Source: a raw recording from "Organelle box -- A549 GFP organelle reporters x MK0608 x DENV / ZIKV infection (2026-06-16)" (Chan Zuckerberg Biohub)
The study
Live A549 human lung adenocarcinoma cells carrying one GFP organelle marker and one mCherry virus reporter are filmed with or without virus, in the antiviral MK-0608 (described as an inhibitor of viral genome replication) or its solvent DMSO.

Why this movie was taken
It is one of 16 fields of the Zika virus plus MK-0608 (30 µM) condition; the comparisons are Zika with DMSO, and uninfected with DMSO or MK-0608. Top left: GFP-SEC61B (endoplasmic reticulum), maximum projection that may not span the whole cell depth. Top right: label-free phase, one plane. Bottom left: mCherry pAL17, a ZIKV translocation sensor; from general knowledge, such sensors are anchored in the endoplasmic reticulum and move into the nucleus once cut by the viral protease. Bottom right: merge, GFP green, mCherry magenta. Four frames, at 0, 6, 12 and 18 h after the first; filming began a few hours after virus was added, dose not given. 0.353 µm per pixel, gamma 0.7, fixed contrast; bright parts can saturate. Bleaching, drift and focus are uncorrected, and cells can move, divide or detach unseen between frames. Not chosen for its content; it may be uneventful.

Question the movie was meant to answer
In Zika-exposed cells kept in MK-0608, do the sensor's location and the SEC61B pattern change over 18 h, and if so in which cells and when?

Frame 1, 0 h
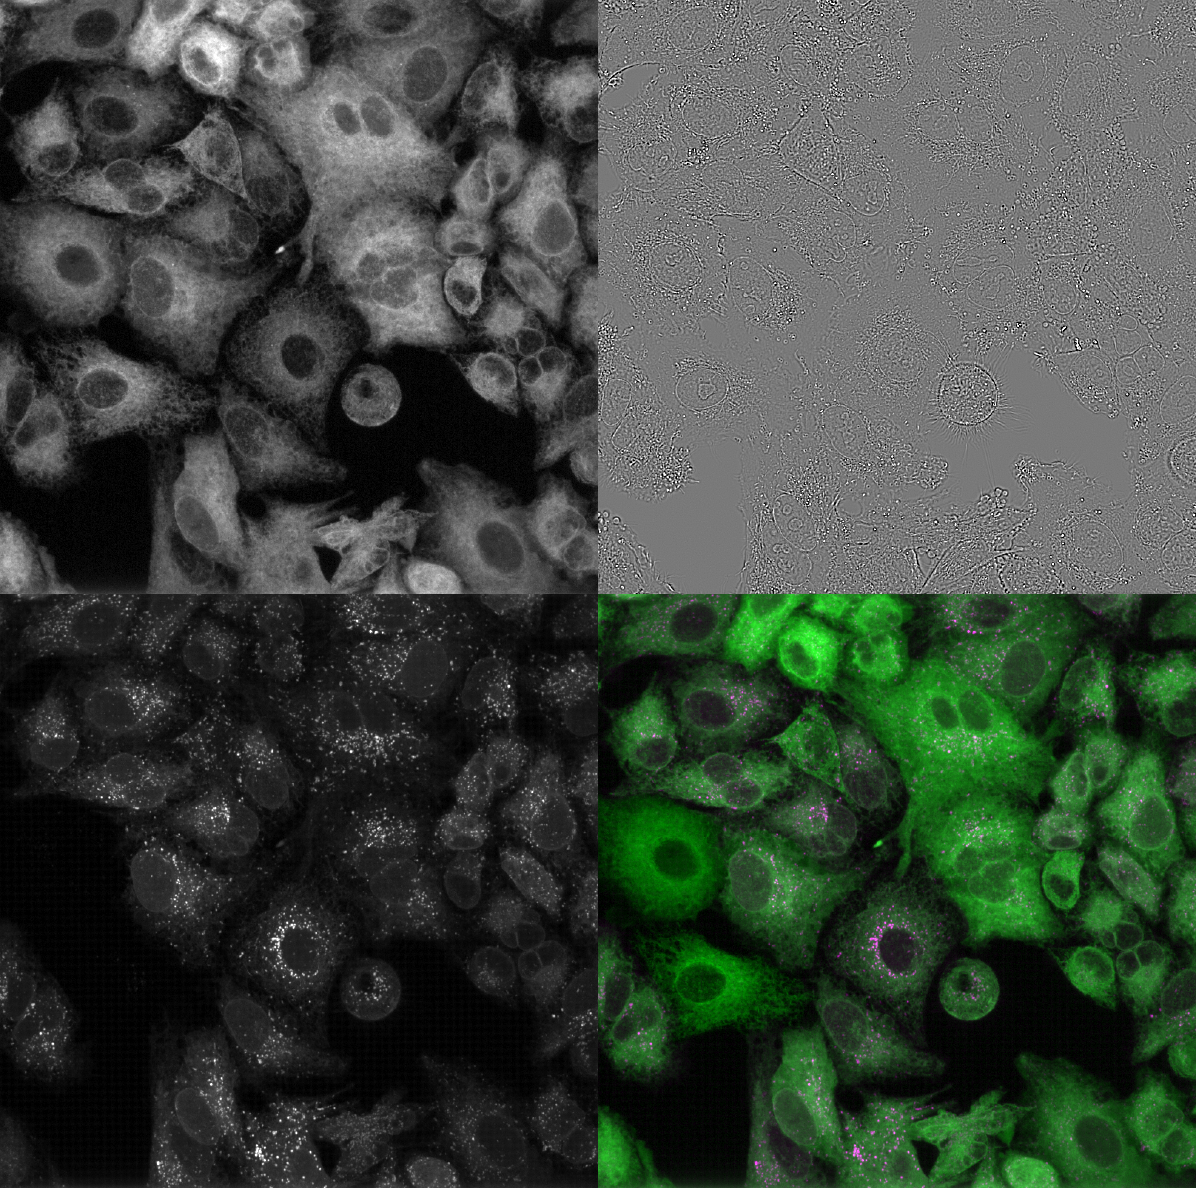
These A549 cells each carry a continuous ER, running from the nuclear envelope to the cell edge and marked here by SEC61B, a subunit of the translocon that threads new proteins into the ER. Zika virus translates its genome at this membrane and, in other work, remodels it into replication compartments, often gathered beside the nucleus. The viral NS2B-NS3 protease should cut the sensor loose from the ER and let mCherry enter the nucleus. MK-0608, a nucleoside analogue, should block RNA copying but not translation of incoming genomes, so the experiment asks whether protease ever accumulates enough to give a signal.

At this point no cell shows clear sensor translocation. Most nuclei are no brighter than their surroundings, and several are outlined by a faint sensor rim, as expected of uncut sensor in the nuclear envelope. The bright sensor puncta clustered near many nuclei are probably mCherry held in lysosomes, since it resists degradation, though this is untested here. Two well-spread cells with strong SEC61B have almost no sensor, so they could not report infection. The ER is mostly an evenly spread mesh, without an obvious juxtanuclear mass. One cell has rounded up on radiating retraction fibres, either for division or while detaching. Infection itself cannot be judged yet.

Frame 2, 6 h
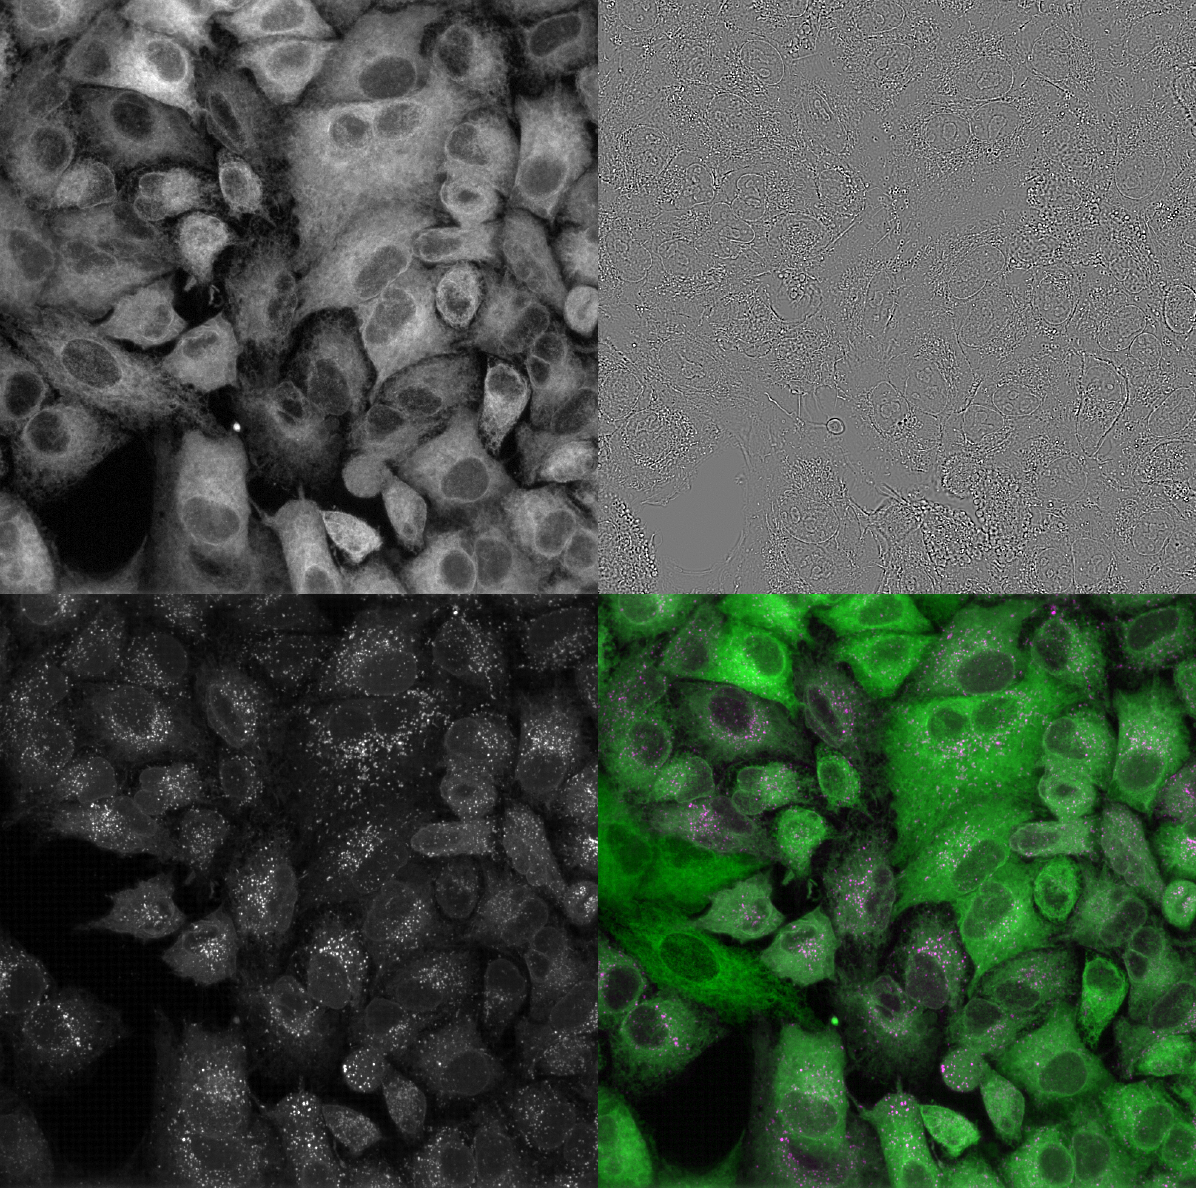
The monolayer has kept migrating and spreading, with no clear sign that viral protease has built up. Cells now occupy most of the gap beside the earlier rounded cell. That cell can no longer be identified, so whether it divided, respread or detached is unknown. Where one large sensor-positive cell lay, there are now two small, similar cells side by side; they are probably its daughters, but no mitosis was caught in the six-hour gap.

Sensor-bearing nuclei still show faint rims and interiors no brighter than the surrounding cytoplasm, so the sensor appears mostly uncut. Its puncta remain clustered beside nuclei, and look more numerous in the large binucleate cell, which fits continued sensor turnover into lysosomes but could partly reflect focus. SEC61B still marks a spread mesh without a new juxtanuclear mass. This is what blocked replication would predict, but uninfected cells, or infection still too early to report, would look the same.

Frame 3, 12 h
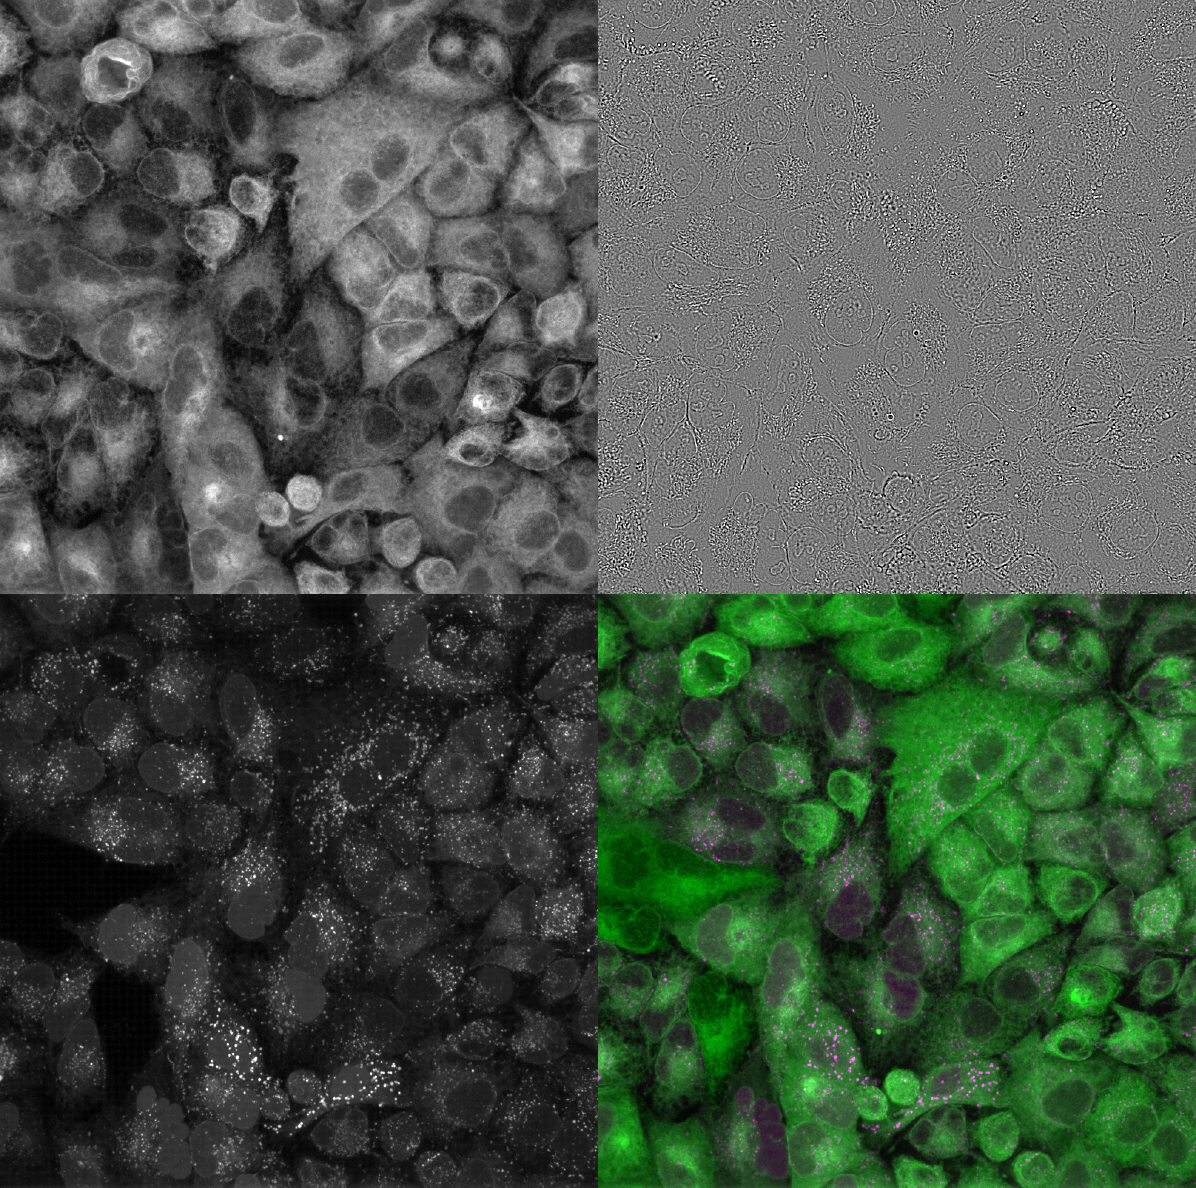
Viral protease is now probably active in a subset of cells: in roughly ten, mostly left of centre and below it, mCherry fills the nucleus evenly and in most clearly exceeds the surrounding cytoplasm, where sensor-bearing nuclei showed only faint rims at 6 h. Several of these nuclei are lobed or indented, as some already were at 0 h.

The ER is changing too. SEC61B gathers into a bright juxtanuclear mass in several cells, and in some of them, such as the cell with an elongated nucleus left of centre, the sensor is also nuclear. This pairing fits Zika replication compartments. A few masses lie in cells without clear nuclear sensor, so they are not proof of infection alone. Many cells, especially on the right, keep dim nuclei and a spread ER.

The 6 h pattern therefore looks more like infection too early to report than complete block. At this time two DMSO-treated Zika fields already show far more bright nuclei, so MK-0608 is probably slowing infection. Leaky replication and translation of incoming genomes could both supply this protease; measuring viral RNA, not reporter controls, would separate them.

Cells have also spread into the lower-left gap, some with almost no sensor.

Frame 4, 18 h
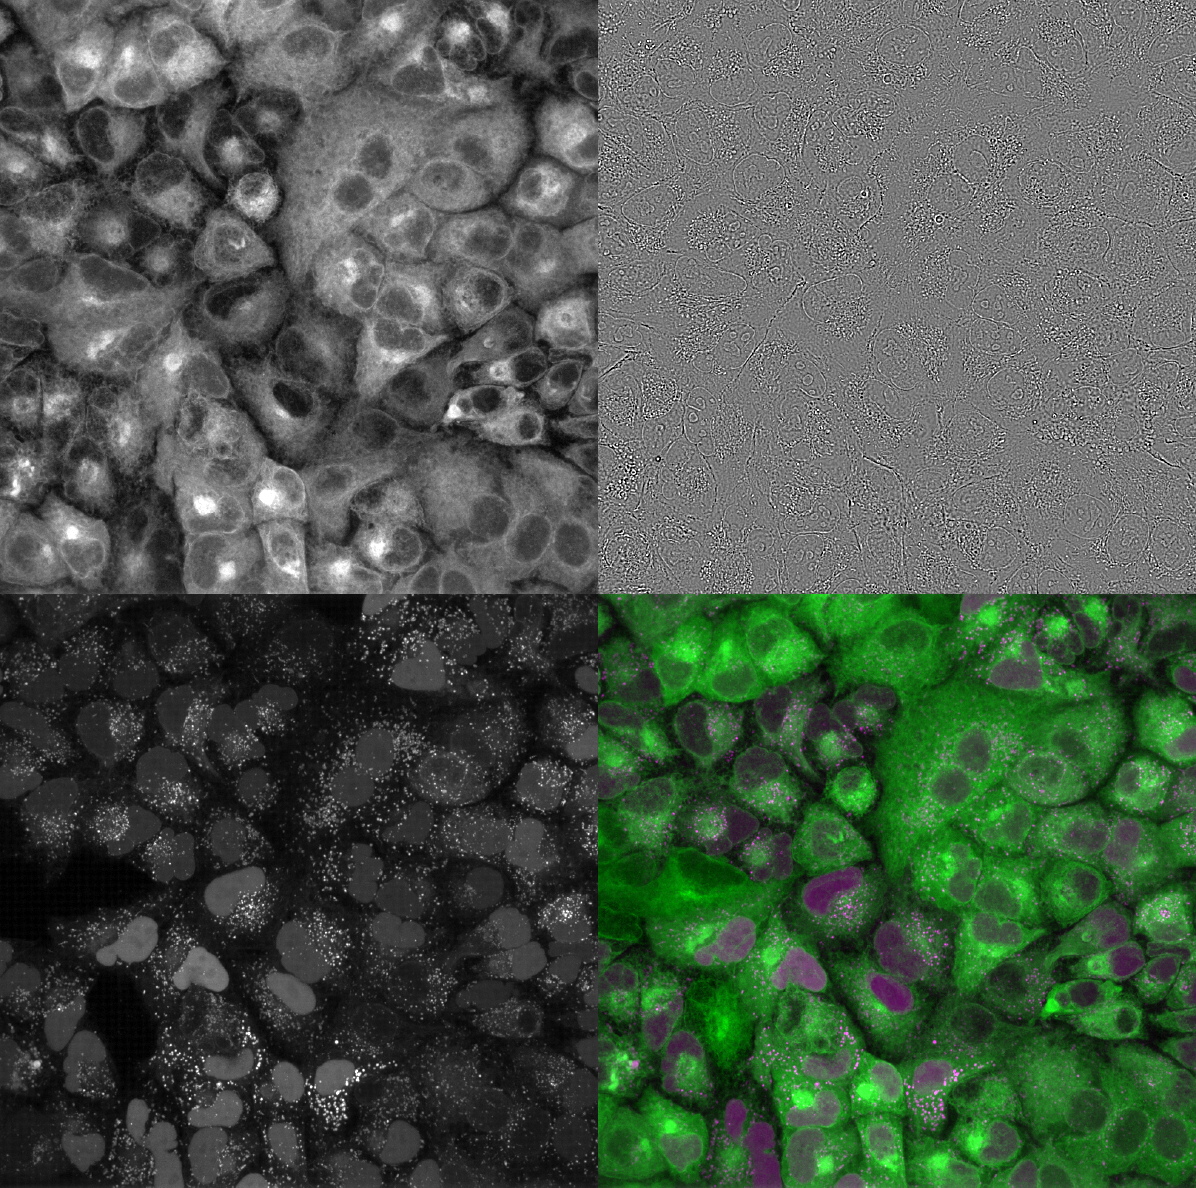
Viral protease activity and ER remodelling have spread through much of the layer, so MK-0608 isn't fully stopping infection here. mCherry now evenly fills many nuclei, most strongly left of centre and in the centre, where several far outshine their cytoplasm. In five nuclei that can be followed from 12 h, the signal has roughly doubled, which fits growing cleavage and nuclear import of the sensor.

In many cells SEC61B has gathered from the mesh into dense juxtanuclear masses, often beside an indented nucleus. The cell with the elongated nucleus noted at 12 h now has a compact mass and a brighter, more bent nucleus. Crowded membranes may press it into that shape, although uninfected A549 nuclei are often lobed too. A mass also appears in a left-side cell almost lacking sensor, probably an infection the reporter cannot show.

The large binucleate cell has begun to report: both nuclei have doubled and stand about fourfold above the dimmed cytoplasm, yet its ER stays spread. Protease activity can therefore precede a visible ER mass. Several lower-right cells keep dim nuclei and a spread ER, suggesting later or absent infection.

Uninfected fields, with or without the drug, develop neither widespread nuclear filling nor these dense masses, so both changes are probably viral. DMSO-treated Zika fields were about this advanced six hours earlier, so the drug seems to delay infection. Neither readout shows whether viral RNA is being copied.

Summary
SEC61B shows the ER where Zika virus makes its proteins, and the sensor should send mCherry into the nucleus once viral protease cuts it. At 0 and 6 h, cells had spread ER meshes and no clearly filled nuclei, several with faint sensor rims. Meanwhile, the layer kept migrating and filling gaps. By 12 h roughly ten nuclei had filled evenly with mCherry, and SEC61B had gathered beside the nucleus in several cells. By 18 h many nuclei were filled, some very brightly, and dense juxtanuclear ER masses were widespread. The likeliest account is a delayed rise of viral protease with membrane remodelling into replication compartments, despite MK-0608. Two uninfected fields, one in DMSO and one in MK-0608, developed neither change on this scale. Whether residual RNA copying or translation of incoming genomes supplies the protease stays open: cut mCherry can accumulate under steady protease, and Zika nonstructural proteins expressed alone can also gather the ER beside the nucleus [PMC10754076]. Sensor puncta, probably lysosomal mCherry, persisted throughout, occur in uninfected cells too, and do not report infection.

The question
Yes, both patterns change. Sensor location is unchanged at 0 and 6 h, becomes nuclear in a subset between 6 and 12 h, and is nuclear in many more cells by 18 h, most strongly left of centre and in the centre. SEC61B masses follow a similar course, and several cells show both. The large binucleate cell moves sensor into both nuclei between 12 and 18 h but keeps a spread ER; several lower-right cells show neither change, and sensor-poor cells cannot report protease. A few cells can be followed from 12 to 18 h, but six-hour gaps prevent most tracking. In two DMSO-treated Zika fields, bright nuclear sensor covered about 10% of the cell area at 12 h and 12 to 18% at 18 h, against 1% and 6% here, and 5% and 9% in a second field of this well. MK-0608 therefore seems to set infection back by roughly six hours rather than stop it, though this rests on one well per condition and unknown dose.

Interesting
1. The two readouts do not always pair. At 18 h one bright-nucleus cell left of centre lacks a comparably dense ER mass, the binucleate cell has nuclear sensor with a spread ER, and some upper-left cells have masses but modest nuclear mCherry. Protease and remodelling may differ in timing, or sensor level and cell volume may vary. Moderately sure; test with frequent imaging, then staining for NS3 and double-stranded RNA.

2. Several ER masses sit in nuclear indentations at 18 h, and at least one nucleus became more bent as its mass condensed. The mass may deform the nucleus, or form in an existing hollow, since lobed nuclei occur at 0 h and in uninfected cells. In other work Zika compartments still moved toward the nucleus without microtubules over a few hours [PMC10754076], so microtubules need not gather them. Moderately sure of the association, unsure of cause; test by following nuclear shape against mass onset in infected and uninfected cells.

3. The drug delays but does not abolish protease signal at 30 µM, although 11 µM of the same nucleoside almost completely blocked Zika antigen in Vero cells [PMC4862633]. A549 cells may activate it less well, a higher dose may bring in more genomes, or the sensor may be more sensitive than antigen staining. Low confidence; test by measuring viral RNA over time across drug and virus doses, with a polymerase-dead genome to show what translation alone gives.

